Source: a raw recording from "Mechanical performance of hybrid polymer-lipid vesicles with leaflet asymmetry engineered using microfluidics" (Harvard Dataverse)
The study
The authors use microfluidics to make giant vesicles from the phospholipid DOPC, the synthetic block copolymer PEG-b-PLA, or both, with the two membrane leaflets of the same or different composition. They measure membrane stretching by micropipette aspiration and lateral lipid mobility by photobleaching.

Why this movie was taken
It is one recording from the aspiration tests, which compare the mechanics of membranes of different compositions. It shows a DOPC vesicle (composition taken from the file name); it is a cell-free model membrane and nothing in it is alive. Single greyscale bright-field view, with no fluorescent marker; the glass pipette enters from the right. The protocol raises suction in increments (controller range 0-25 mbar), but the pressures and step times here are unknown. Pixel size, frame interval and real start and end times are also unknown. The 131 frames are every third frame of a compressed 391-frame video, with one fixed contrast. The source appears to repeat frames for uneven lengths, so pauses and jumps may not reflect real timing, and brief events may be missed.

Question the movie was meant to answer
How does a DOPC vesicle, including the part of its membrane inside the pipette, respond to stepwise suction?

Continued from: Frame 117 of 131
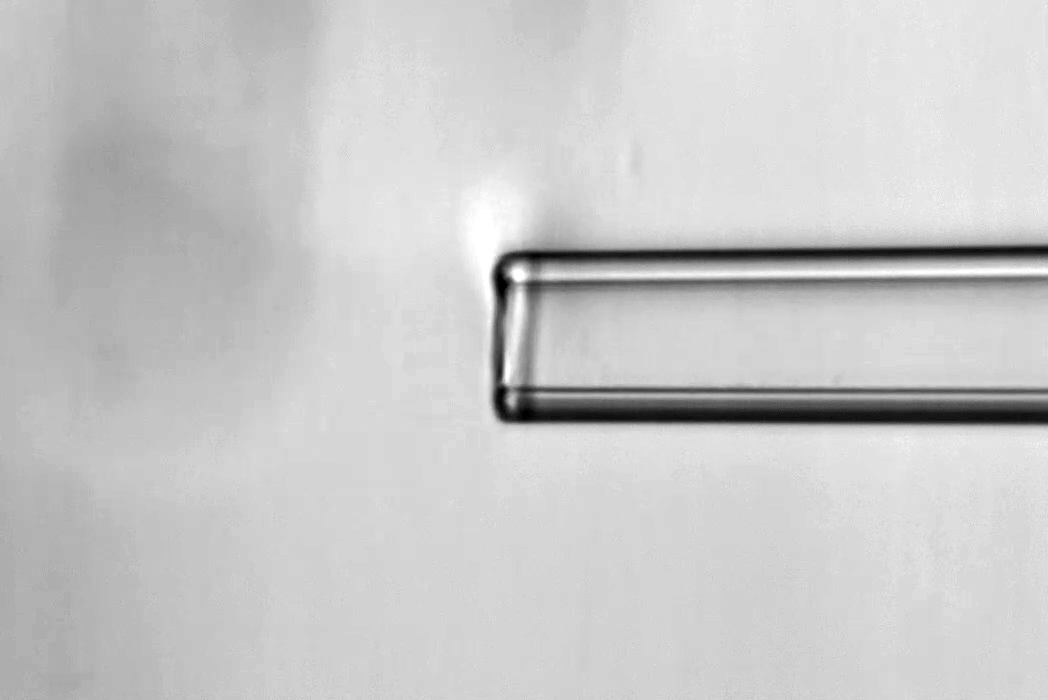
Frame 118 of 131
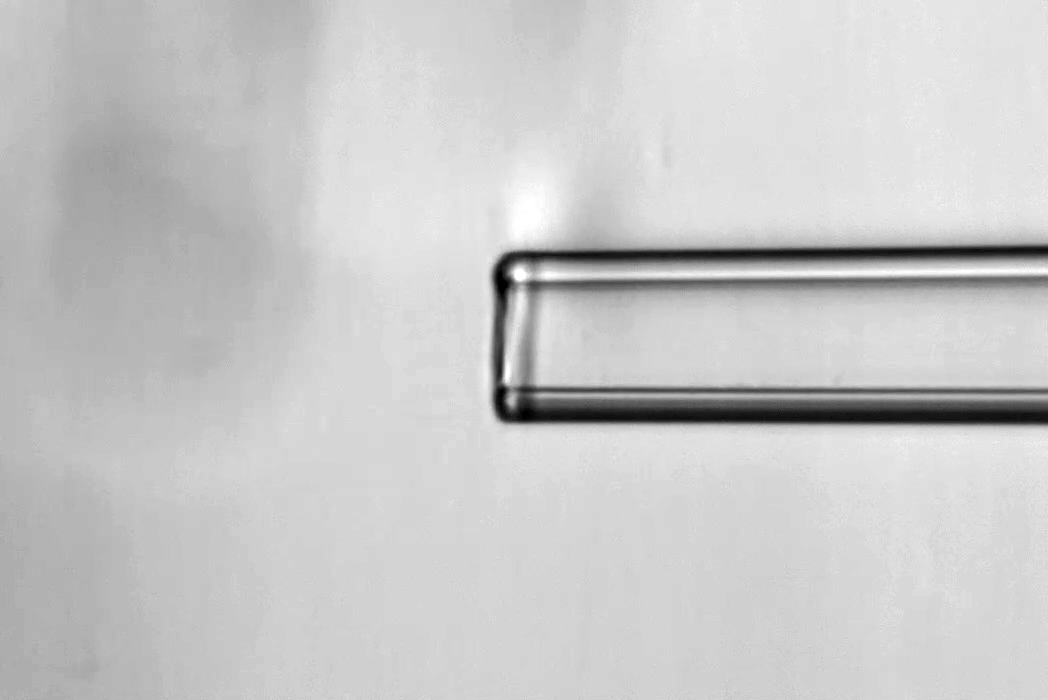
The last visible solution from the lysed DOPC vesicle is now being carried past the pipette rather than into it. The plume has lost its tapering link to the mouth and slid along the outside of the glass, away from the opening. The faint speck nearby moves the same way by a similar distance, which supports a shared bath drift, or movement of the chamber relative to the pipette. The shading beside the plume travels with it, as expected for a parcel of solution with a different refractive index.

The layer of vesicle solution inside the bore has cleared, so inflow of contents has stopped being visible just as the plume separates from the mouth. Suction could still be on, drawing in plain bath, which would leave no trace; flow into an open bore also weakens quickly with distance from the mouth. The patch narrows while staying bright, so mixing is incomplete. No membrane has reappeared at the mouth or in the visible bore, and the vesicle has not resealed there.

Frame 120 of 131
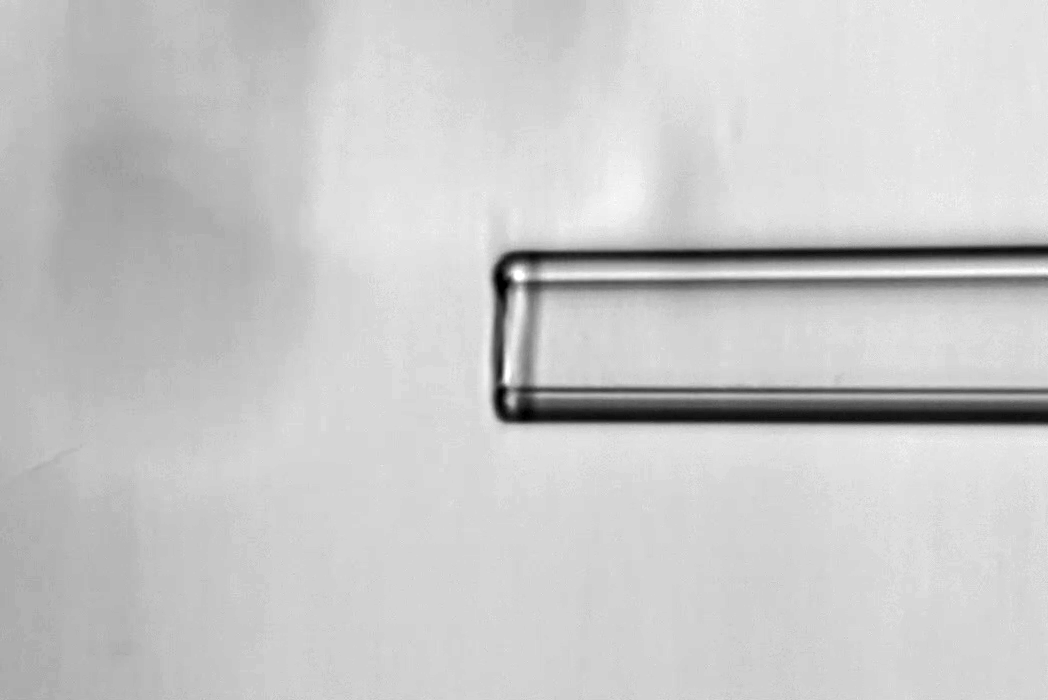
The solution released by the lysed DOPC vesicle is mixing into the bath as it is carried further along the outside of the pipette. The patch moves away from the mouth in both sampled steps and loses about a third of its brightness. With no membrane holding it together, diffusion and shear can erase its refractive-index difference, although drift out of focus could also dim it.

The speck beyond the patch moves with it by nearly the same distance, while another faint object near the far edge of the bath shifts the same way by less than half as much. Unequal displacements fit flow in the bath better than rigid movement of the chamber.

A faint streak at the pipette lip may be trailing solution, too weak to show whether suction continues. A thin filament appears far upstream in the last frame; because the drift runs from there toward the pipette, it is probably unrelated debris rather than a DOPC remnant. The bore and mouth remain without visible membrane.

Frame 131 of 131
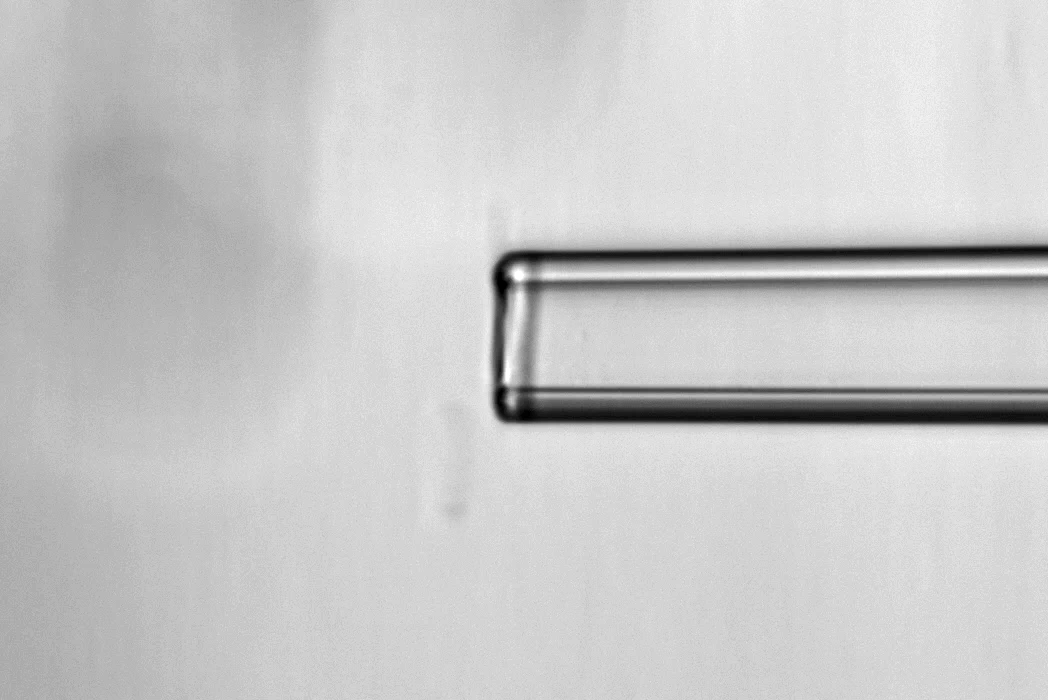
The solution released by the lysed DOPC vesicle has dispersed until it no longer refracts visibly. The patch slides further along the outside of the pipette and fades into the bath about midway through the interval. With its source gone, diffusion and shear finish evening out the solute difference, and the drift carries the rest away.

A faint elongated object approaches from upstream and ends just outside the mouth, below its lower lip. It probably was not part of this vesicle, because the drift would have carried remnants the other way. At first it moves nearly as fast as the downstream speck; later the speck slows and the object covers more than half again its distance. Such changing, unequal speeds show bath flow rather than a rigid shift of the chamber, and could include suction near the mouth, but the object has not been drawn in.

No tongue or resealed vesicle appears, so lysis was irreversible over the recorded period. The creep before rupture was not mainly water loss, but it still cannot be divided between stretching, smoothing and reserve membrane without pressure readings.

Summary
This DOPC vesicle is a fluid bilayer enclosing nearly fixed volume, so suction creates tension throughout the membrane and the aspirated length reports area gained. A shallow cap sits in the bore at frame 1, holds until about 26, and advances slightly by 35. By 51 it is nearly hemispherical; by 68 it is a cylindrical tongue whose curvature is set by the bore. It then lengthens in small, even increments through 114, as the outer body shrinks by about 2.6% in diameter. Image proportions give roughly 6–8% apparent area gain. Water loss at constant membrane area would have shrunk the diameter by 6–7%, and transfer at fixed volume by about 2%, so water loss was minor. By 115 the vesicle has lysed, probably because a pore opened beyond the size at which it could close. Part of the released solution rushes down the bore (115), then drains along one wall (116–117) and is gone from it by 118, so suction was probably still on. The rest forms a refracting plume that drifts along the outside of the pipette and disappears between 120 and 131. No membrane reseals. Times are frame numbers; real times are unknown, but a bath speck drifting at a nearly constant rate through 1–114 suggests that the early hold and the later even pace are real.

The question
Under suction, the DOPC membrane feeds progressively into the pipette, passing from cap (1–51) to tongue (68–114), without visible retreat or sudden run-in while intact. The body stays round and shrinks slightly, then the vesicle lyses abruptly and irreversibly (114–115; no resealing through 131). The movie answers the question partly. It shows deformation and failure clearly, but pressures are not displayed and no distinct steps can be assigned, so neither tension, stretching modulus nor rupture tension can be calculated. Increasing suction is the likeliest driver, inferred rather than seen. True lipid stretching cannot be separated from smoothed undulations or reserve membrane.

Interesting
1. The vesicle gained roughly 6–8% apparent area before lysis (1–114), more than the 5% or less generally associated with lipid vesicles [PMC4813965]. Smoothed undulations or excess lipid from microfluidic assembly may have contributed; softening by solvent is less likely, since oil residues barely changed elasticity in emulsion-made POPC vesicles [PMC11365108]. Confidence is moderate in the gain, low in the cause. Prestress vesicles, cycle suction below lysis to test reversibility, and compare electroformed DOPC; image solvent with a dye or Raman microscopy.

2. After gathering pace between about 27 and 40, the tongue advanced almost evenly, with no plateaus and a slight quickening near the end (40–114). Suction steps may have been fine or closely spaced, or reserve membrane may have entered slowly. Confidence in the even pace is moderate, because the bath drift gives an independent check; confidence in the cause is low. Record synchronised pressure at high speed and hold each step to test for creep.

3. Lysis was sudden and left no visible resealed vesicle, while the released solution stayed refractive for several frames (115–124). In the companion recording, a vesicle of unrecorded composition instead lost its contents down the bore over more than ten frames while a sagging shell stayed at the mouth, so failure can also be gradual. Complete lysis here is well supported; an inside–outside solute difference is probable. Fluorescent membrane and cargo, high-speed imaging, and refractive-index-matched solutions would reveal pore growth, where the lipid goes, and what makes the cloud.

